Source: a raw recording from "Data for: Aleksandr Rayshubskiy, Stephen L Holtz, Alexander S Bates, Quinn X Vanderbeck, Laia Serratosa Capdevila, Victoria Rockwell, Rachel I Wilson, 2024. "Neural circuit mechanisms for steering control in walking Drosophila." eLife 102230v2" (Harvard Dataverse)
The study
The paper concerns steering control in walking Drosophila. This deposit holds 177 volumetric two-photon trials of the central complex, from four experimental and four control flies.

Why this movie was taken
It is one trial of that set (experimental fly 17, trial 5), not chosen for what it shows. From file labels, the fly is inferred to carry GCaMP6f (brighter when calcium rises) in E-PG compass neurons and the ATP-gated channel P2X2 in P-EN1 neurons, so that puffs, presumably of ATP, could activate P-EN1; controls are inferred to lack the P-EN1 driver. Top: green is channel 1 (inferred GCaMP6f), magenta the red detector (source unknown). Bottom: green dF/F of the same field, black-red-yellow-white for 0 to 3.9, relative to each pixel's 20th percentile. 250 frames, 0.2421 s each, 0 to 60.5 s. Inferred puffs at 7.3, 21.8, 36.1 and 51.8 s; substance, dose and site are not recorded. Each frame averages 3 volumes of 16 planes (nominal 4 µm step), so depths overlap. Smoothed, no motion correction: brain movement can change dF/F. Neuropil, orientation and scale are not given; walking is not shown.

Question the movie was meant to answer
Does the green signal change over the trial, where in the field, and is any change related in time to the puffs?

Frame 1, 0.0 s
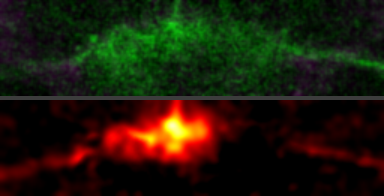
E-PG neurons, the fly's compass cells, are being followed through calcium in GCaMP6f. In other work, their dendrites tile the ring- or arc-shaped ellipsoid body and their axons run to the protocerebral bridge and the gall [PMC5440168]. Local excitation and broad inhibition hold one patch of activity, the "bump", whose position tracks heading. P-EN1 neurons carry turning signals from the bridge back to the ellipsoid body with an offset, pushing the bump around as the fly rotates. Here P-EN1 cells presumably carry P2X2, so ATP should depolarise them directly and test whether they can move the compass, and perhaps steering, without a real turn.

The broad neuropil, with a midline process and thin tracts leaving on both sides, is probably the ellipsoid body with E-PG axons, though the file does not name it.

Before the first puff, E-PG calcium is already unevenly distributed: dF/F is highest at the base of the midline process and extends into one half of the neuropil, while much of the other half stays near baseline, although its resting GCaMP6f is visible. That fits a single bump from ongoing activity. Both lateral tracts also read as modestly raised, but the brain sits slightly out of its usual place in this first frame, which alone can raise dF/F along thin tracts, so axonal activity is not established. Overlapping depths blur the bump's true position on the ring.

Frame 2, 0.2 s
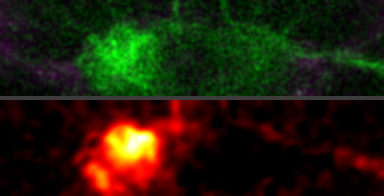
E-PG activity is now concentrated in one lateral half of the neuropil. Calcium there has risen to the top of the dF/F range in a compact patch, while at the base of the midline process it has fallen to a modest level. The opposite half stays near baseline, so the pattern still fits a single bump, with inhibition probably keeping the rest quiet. No puff has been given, so if the bump moved, ongoing activity or a turn by the fly drove it, not P2X2.

The size of the jump in one 0.24 s step calls for caution. GCaMP6f decays over a few hundred milliseconds in other neurons, so a near-complete midline loss would be fast. The resting anatomy changed too: the tract beside the active half has faded, a second thin process appears near the midline, and the centre looks hollow, as an ellipsoid body might. Brain movement or a different depth sampled in the first frame probably accounts for part of the shift, so 0.0 s is a weak reference for bump position.

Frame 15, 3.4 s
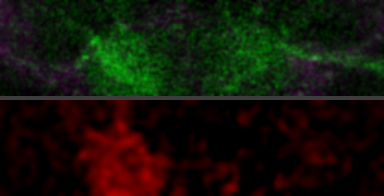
The E-PG bump swells, then fades in place. Calcium stays in the same half of the neuropil, peaks near 1.2 s as a second focus at its outer edge brightens too, then falls steadily until only a weak rise remains at 3.4 s. The fine processes next to the active patch and the opposite lateral tract dim as well, which suggests fewer spikes reaching the axons. The fall takes about 2 s, slower than GCaMP6f decay in other neurons, so firing probably waned gradually rather than stopping at once.

No equally strong patch replaces it. The faint spots in the opposite half are near noise, so a turn of the bump around the ring is not shown. In other work, bump amplitude drops when flies stop moving; that could explain this, but walking is not shown. Activity leaving through the cropped edge or a small brain shift could also contribute.

With no puff yet, this shows how much E-PG calcium varies spontaneously. The steady position after 0.2 s supports treating 0.0 s as unreliable.

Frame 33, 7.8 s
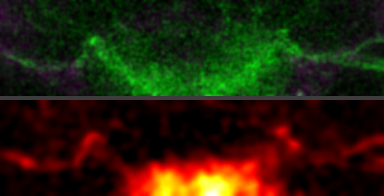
The E-PG bump nearly vanishes, returns on its original side, then gives way to strong calcium across the midline just after the first inferred puff. E-PG calcium is near baseline at 4.1 to 4.9 s, then recovers in the same half by 6.3 s, so the heading circuit may have kept its position, or its inputs restored it. By 7.0 s that patch has weakened and faint activity spans both halves, so some change preceded the puff.

About 0.2 s after it, midline calcium along the cropped edge has nearly tripled, and by 7.8 s it is near the top of the range while the former patch is quiet. P2X2-driven P-EN1 cells could have excited E-PG neurons here and moved the bump, as their offset wiring predicts. The neuropil now looks V-shaped because the arc beside the cropped edge has become its brightest part; surrounding tissue seen by the second detector stays in register, so brain movement explains little. Tracts on both sides brighten too, as axons of active cells would. A spontaneous turn is also possible; one puff cannot rule it out.

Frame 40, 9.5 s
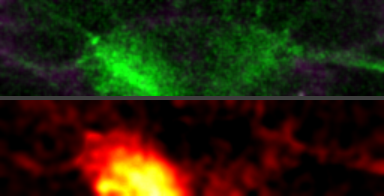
The E-PG population passes through a broad, high-calcium state and then settles back into one compact bump in the opposite half of the neuropil. About 0.7 to 1.0 s after the inferred puff, calcium peaks and leans from the midline into the half beside the forked tract, where two small knots, probably neurites of the active cells, brighten with it. By 8.7 s both halves are similarly active, and by 9.2 s both have faded to a modest level. Within one more step, the far half more than doubles while the first falls near baseline.

The knots hold position, and surrounding tissue in the second detector stays in register through the final jump, so these changes are mainly calcium.

P2X2-driven P-EN1 input may have disturbed the bump, with mutual inhibition then selecting one site. The bump is not seen travelling smoothly; it could have crossed cropped neuropil, or a turn by the fly could have moved it.

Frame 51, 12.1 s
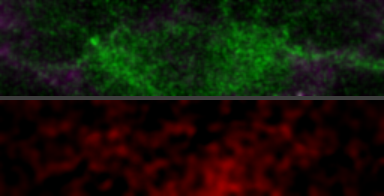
The E-PG bump holds one position for about two seconds while it weakens, partly recovers, then collapses. Calcium stays within the same half of the neuropil from 9.5 to 11.7 s, so the jump at 9.5 s set a lasting position. It sags near 10.9 s and rebounds by 11.4 s, which suggests that drive to these cells fluctuated. While the bump is strong, the other half sits near or below baseline, as broad inhibition would predict.

Calcium wanes first near the cropped edge, so by 11.7 s its peak lies farther inside the field. That could be a small drift along the ring or uneven fading. The patch then drops to near baseline within about 0.5 s, fast but plausible for GCaMP6f if firing stopped. A faint rise appears in the opposite half beside the midline, perhaps from released inhibition or a bump re-forming there. Surrounding tissue shifts only slightly, so movement does not explain the collapse.

A similar slow fading occurred before any puff, so this decline need not reflect P-EN1 activation.

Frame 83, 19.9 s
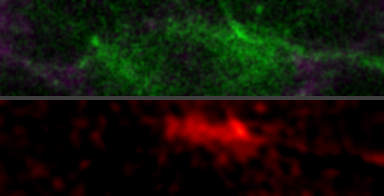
After the collapse, E-PG activity stays weak and mostly two-sided, then gathers into a band along the ring's far margin before the second puff. Calcium rises in the half with the outer knot by 13.1 s, but within a second the opposite half leads, and until about 18 s both hover at a low level, with only brief rises on the knot's side, as at 17.3 s. No site wins clearly. Heading drive may be too weak to hold one bump, so a kept memory of the old position is not shown.

By 18.7 s this activity has faded, and two weak foci appear along the neuropil margin farthest from the cropped edge. By 19.9 s these have become a moderate band across the midline into the half without the outer knot, while the knot's half lies near baseline. This position resembles a bump on the far part of the arc, though its approach is not seen as smooth travel. A process joining the band brightens too, probably a neurite of active cells, although its sudden sharpness could partly reflect a depth change.

A turn or spontaneous drift could explain this shift, about 12 s after the first puff.

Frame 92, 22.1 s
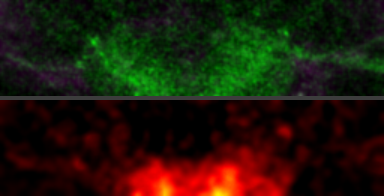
E-PG calcium first disperses, then surges across the midline at the cropped margin about 0.3 s after the second inferred puff. From 20.4 to 20.9 s the compact band weakens and spreads into both halves along the far margin. By 21.4 s it is mostly gone, leaving a weak patch nearer the cropped edge in the half without the outer knot. At 21.9 s, around the puff, the knot's half rises, and one frame later both sides join in a strong band while the far margin is quiet.

This repeats the site and timing seen after the first puff. In other work, optogenetic activation of P-EN neurons reliably raised E-PG calcium [PMC5440168], so P-EN1 drive is now a stronger candidate. As before, activity was weak and broad beforehand, which may have made the bump easy to capture.

The neuropil looks V-shaped again because its lit arc lies at the cropped margin; surrounding tissue keeps its place, so movement is a poor explanation. A sensory reaction to the puff remains possible.

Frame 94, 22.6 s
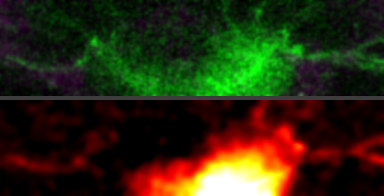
E-PG activity now shifts from a two-sided band to one dominant, very strong patch in the half beside the forked tract. Calcium there climbs over two steps until its core saturates the dF/F range at the cropped margin, 0.6 to 0.8 s after the second inferred puff, so the true peak is hidden. The other half's focus stays moderate and barely changes, so inhibition recruited by the stronger site, if present, does not yet silence it.

The two small knots and the forked tract brighten with the patch, probably as excitation spreads through neurites of the same cells. GCaMP6f itself brightens while the opposite knot and surrounding tissue hold position, so this growth is mainly calcium.

The first puff was followed by the same lean into this half at a similar delay. Repeatable P-EN1 drive to particular E-PG cells would explain that, although two puffs still cannot exclude a coincident turn or a puff-evoked reaction.

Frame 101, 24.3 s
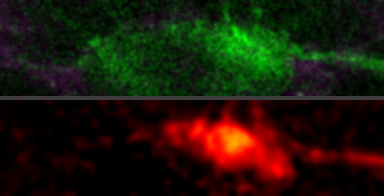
The puff-associated E-PG surge subsides into a single, weaker bump that shifts along the ring, away from the cropped margin. The saturated core shrinks from 22.8 s and calcium drops steeply between 23.3 and 23.8 s. By then the other half's share has gone, leaving one patch inside the half beside the forked tract. By 24.3 s that patch lies at the far margin and reaches toward the midline. These successive positions suggest a bump travelling around the arc, perhaps as P-EN1 drive wears off or as the fly turns.

The two knots stay bright until about 23.3 s, after the core starts to fade, then dim. The bright V gives way to an arch because the active part of the ring has moved; surrounding tissue shifts by little, so the travel is mainly calcium rather than a change of depth.

After the first puff, the bump reappeared in the other half at a similar delay. The early response repeats, but its later path does not, so ongoing heading input may set where the bump goes next.

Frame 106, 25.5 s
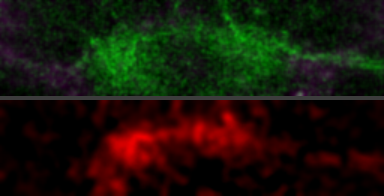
The E-PG bump holds along the far margin for about a second, then activity shifts abruptly into the half with the outer knot. From 24.3 to 25.3 s calcium first drains from the bump's outer flank, while its core and weaker foci reaching toward the midline persist. Within one step the core falls to a weak level and the opposite half rises from near baseline to a moderate patch, joined to it by a faint band. A bump sweeping across the midline, blurred by averaging three volumes and by GCaMP6f decay, would look like this; so would a jump between sites.

The outer knot, lateral tract and surrounding tissue stay in place, so this switch is mainly calcium. The process entering the bump dims with it, as neurites of those cells should.

Activity reached this half after the first puff too, but about 2.2 s after it and beside the cropped margin, versus about 3.7 s here and by way of the far margin. Opposite routes and looser timing fit heading input or a turn better than direct P-EN1 drive.

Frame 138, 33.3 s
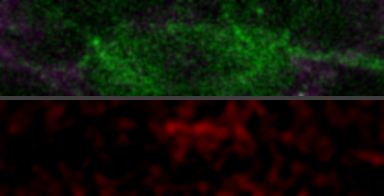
The E-PG bump completes its switch into the half with the outer knot, then alternates between two positions while losing strength. By 26.7 s calcium fills one patch there and the midline has quietened, as competition through inhibition would predict. Activity is weak on both sides at 28.2 s, forms a band across the midline along the far margin at 29.4 s, returns to the knot's half at 30.6 s with an arm toward the midline, fades by 32.1 s, and lies weakly across the midline again at 33.3 s.

The hollow arch, outer knot and lateral tract stay nearly in place, so most of this is probably calcium. Adjacent sites and the connecting arm fit a bump swinging back and forth along the arc, perhaps as the fly turns, though jumps between sampled moments remain possible.

No puff falls here, so position changes alone are not evidence of P-EN1 drive. The strong midline surge at the cropped margin does not recur, leaving that surge the more puff-specific feature.

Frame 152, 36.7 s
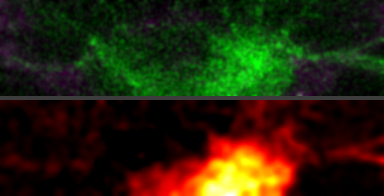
The E-PG bump rebuilds in the half with the outer knot, then within about 0.3 s of the third inferred puff begins to give way to a patch in the half beside the forked tract. Weak activity across the midline gathers into the knot's half by 34.5 s, strengthens to a moderate patch by 35.5 s, and is slightly weaker but still there at 36.2 s. At 36.4 s the opposite half lights up as the old patch halves; by 36.7 s the new patch is very strong and the old one's outer part is near baseline, leaving a weaker arm across the midline toward the new peak at the cropped margin.

Three puffs have now been followed by this surge in nearly the same place, which strengthens the case for P-EN1 drive onto particular E-PG cells. This time an established bump was displaced, so dispersed activity beforehand is not required; inhibition recruited by the stronger site could silence the old one.

GCaMP6f itself brightens strongly while surrounding tissue stays in register, so this is a calcium rise rather than movement. A sensory reaction to the puff remains possible.

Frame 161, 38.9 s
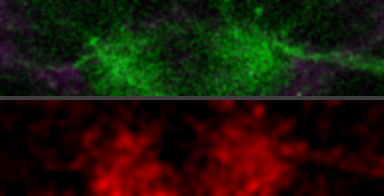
The puff-associated E-PG surge peaks, withdraws from the midline into the half beside the forked tract, flares there once more, then collapses. Its core saturates dF/F at the cropped margin about 0.8 s after the third inferred puff and is still saturated in part at 37.4 s, with an arm across the midline. By 37.9 s the arm has shrunk, and by 38.1 s that half, which had dimmed, is as strong again but farther from the margin, much like the path after the second puff. P-EN1 drive may set the first site, with the bump then moving along the arc as that drive wanes.

The knots and even the opposite lateral tract brighten at 37.4 s. Surrounding tissue stays in register throughout, so both this and the later change from V to arch probably follow which cells are active rather than a depth change.

Between 38.4 and 38.9 s the patch falls to a weak level while the opposite half rises from near baseline to match it. This could be a bump caught between sites, as at 8.7 s, or weakened competition; no winner is visible yet.

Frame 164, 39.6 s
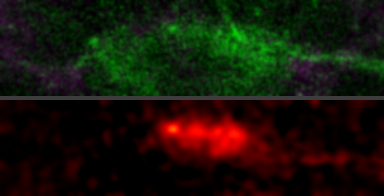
E-PG activity resolves into a single bump, which then spreads toward and just across the midline. By 39.1 s the half away from the prominent lateral tract has fallen to near baseline, while the half beside that tract has tightened into a moderate patch, so the two-sided state at 38.9 s was brief. Inhibition probably helped the stronger site win.

Over the next two steps calcium extends along the far margin to the midline as the outer flank fades. Gain at the leading side and loss behind it is what a bump moving around the arc should look like, and it resembles the bands at 19.9 and 29.4 s. This comes about 3 s after the third inferred puff, so a turn or ongoing heading input seems likelier than direct P-EN1 drive.

The sharpest focus coincides with a compact GCaMP6f spot, probably a neurite of the active cells. That spot and a nearby process also sharpen at rest, so a small depth change may exaggerate the advance.

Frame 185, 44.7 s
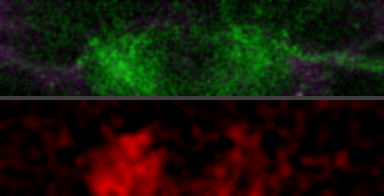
The E-PG bump fades, flickers and almost disappears at the far margin, then re-forms elsewhere and changes sides. The band across the midline weakens by 40.3 s, revives modestly at 40.8 s, and persists only as a faint midline focus from 41.3 to 42.3 s. Both halves are close to baseline at 43.0 s. By 43.5 s a moderate patch has risen in the half beside the prominent lateral tract; it fades as the opposite half rises, and by 44.7 s that opposite half holds the dominant patch.

The neuropil outline and lateral tract barely move, and GCaMP6f itself brightens on each active side in turn, so this is mainly calcium. The two patches overlap in time at 44.2 to 44.5 s without a strong joining band, so the bump may have passed through cropped neuropil or been exchanged under mutual inhibition.

Re-forming away from the faded band shows that a silent bump need not keep its position; renewed heading input, perhaps as the fly resumed turning, could have placed it. About 8 s after the third puff, direct P-EN1 drive is unlikely, and neither patch approaches the puff-associated surge in strength.

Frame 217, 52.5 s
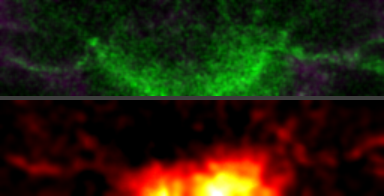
E-PG activity weakens, forms a brief band at the far margin, runs down, then surges across the midline at the cropped margin after the fourth inferred puff. The bump in the outer knot's half peaks near 45.2 s and wanes unevenly until 47.4 s. From 47.9 to 48.4 s calcium instead fills a moderate band across the far margin, reaching into the half beside the forked tract, as at 19.9 s. It fades within about half a second, leaving faint foci, and by 51.3 s both halves are weakly active with no clear winner, probably reflecting little heading drive or a stationary fly.

The surge is already strong on both sides of the midline at 52.2 s, about 0.4 s after the puff. At 52.5 s it reaches the top of the range, strongest just beside the midline in the forked tract's half. All four puffs have now been followed by nearly the same pattern, whether a bump was established or not. Coincident turns are therefore unlikely, and P-EN1 drive onto a fixed set of E-PG cells fits well.

Surrounding tissue stays in register here, as at the earlier puffs, so movement is not a serious rival; a sensory reaction to the puff still is.

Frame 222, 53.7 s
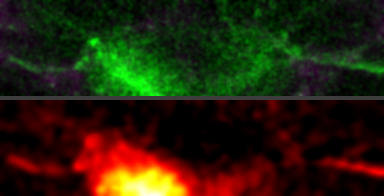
The puff-associated E-PG surge first leans into the half beside the forked tract, then hands over to the opposite half while calcium is still high. Its core saturates dF/F from 52.7 to 53.0 s, about 0.9 to 1.2 s after the fourth inferred puff, and the two knots brighten with it. By 53.2 s both halves are active, by 53.5 s the opposite half leads, and by 53.7 s it holds a near-maximal patch while the first side is weak. Calcium fades in the first pair of knots and the forked tract as the outer knot and its process brighten, so neurites on each side follow their own active patch.

The outer knot and surrounding tissue hold position, so this exchange is mainly calcium. The cross-fade fits a bump sweeping through the midline or competing sites under mutual inhibition. At about 1.9 s after the puff, waning P-EN1 drive, heading input or a turn could have released it.

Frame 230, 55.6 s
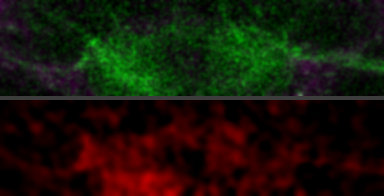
The E-PG bump holds the outer knot's half only briefly, then loses strength without a lasting rival taking over. At 53.9 s calcium spreads inward from the cropped margin while the opposite half goes quiet, which completes the handover and fits inhibition from the winning site. Calcium then nearly halves within half a second and is weak by 54.9 s, fast enough that firing probably dropped sharply and GCaMP6f decay set much of the pace.

With the winner weakened, the two halves are nearly matched at 54.9 s and both are moderately active at 55.2 s. The knot's half leads modestly at 55.4 s and fades again by 55.6 s, so competition persists without a strong bump. Both lateral tracts brighten briefly with the two-sided rise and then dim, as their axons' activity should.

The outer knot and surrounding tissue stay in place, so this decline is mainly calcium. By nearly 4 s after the fourth puff, P-EN1 drive has probably waned; weak heading input or a stationary fly could leave the network unsettled.

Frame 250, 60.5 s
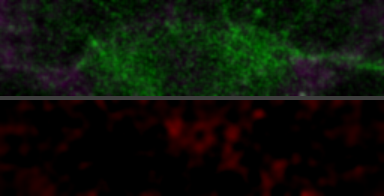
The E-PG network re-forms a bump without a puff, swings it across the midline, then runs down again. At 56.4 s only a small midline focus at the far margin remains. By 57.3 s it has grown into a moderate band reaching into the half beside the prominent lateral tract. It weakens by 57.8 s, a focus appears in the outer knot's half at 58.1 s, and by 58.6 s calcium is strongest at the far midline, before filling the knot's half at 58.8 to 59.0 s. By 59.3 s that patch has gone and a weaker midline focus remains, fading to the end. These linked positions favour a bump moving to and fro along the arc over a jump between distant sites, probably driven by a turn or heading input.

The brain shifts slightly in this stretch, too little to carry activity from one half to the other, so this is mainly calcium. At about 7 s after the fourth puff, the bump is only moderate, well short of saturating dF/F, and lies away from the midline surge site. Bump movement is therefore common here without puffs; the early midline surge after all four remains the best candidate for P-EN1 drive.

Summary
E-PG neurons presumably encode heading as a calcium bump held by local excitation and broad inhibition. In other work, P-EN neurons excite E-PG cells and shift this bump during turns [PMC5440168]. Here the neuropil, probably the ellipsoid body, often carried one active patch while the rest stayed near baseline, as such a network should, but between puffs activity was sometimes weak and two-sided (13.4 to 18 s).

Without puffs in the preceding seconds, the bump moved along the far margin (19.9, 25.5, 29.4, 39.6, 48.4 s), nearly vanished (4.1 to 4.9, 43.0 s), and crossed the midline late (57.3 to 58.8 s) before fading to weak activity by 60.5 s.

Within about 0.2 to 0.4 s of each inferred puff, strong calcium began to rise at the cropped margin, spanned the midline (7.8, 22.1, 36.7, 52.5 s) and leaned into the half beside the forked tract. P2X2-driven P-EN1 input onto particular E-PG cells would explain this. The bump then left that site at varying times and by different routes, probably under heading input and mutual inhibition.

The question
Largely answered for this trial. E-PG calcium changes throughout, in both halves, at the midline and in some tracts. One response is clearly related to puff time: the surge at the cropped margin, at 7.5 to 8.5, 22.1 to 23.1, 36.4 to 37.4 and 52.2 to 53.2 s. Margin dF/F across the midline rose from about 0.1 to 0.3 before each puff to 2.6 to 3.1 after it, and outside the puff responses never exceeded about 0.7. Movement is an unlikely cause, because surrounding tissue in the second detector stayed in register at every puff; the V-shaped look is the lit arc itself. Single trials from two other experimental flies surged near the same part of the neuropil (four of four puffs, and clearly after five of six). Two driverless control trials (six and ten puffs) showed no repeatable puff pattern, although one had small, inconsistent rises there. This supports P-EN1 drive, but puff content, site and walking are not shown, and only one trial per control fly was compared.

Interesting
1. The surge begins in nearly the same place whether the bump was dispersed (21.4 s) or established in the opposite half (36.2 s). A fixed subset of P-EN1 cells, perhaps those nearest the puff, may override the bump. Moderately sure. Test: puff single bridge glomeruli on each side and map where E-PG activity lands, in experimental and driverless flies.

2. The aftermath varies. Activity reached the knot's half past the cropped margin about 2.2 and 1.7 s after puffs one and four, but by way of the far margin 3.7 s after puff two; after puff three the forked-tract half won a brief two-sided contest (38.9 to 39.1 s). Heading input may decide where a released bump goes. A guess. Test: record walking and repeat in darkness or with a fixed visual cue.

3. The bump almost disappears, then returns on the same side (4.9 to 6.3 s) or elsewhere (43.0 to 44.7 s). Heading memory may survive weak activity only sometimes. The fading is fairly certain; its meaning is not. Test: compare bump amplitude and return position with walking speed and turning while imaging the whole ring.

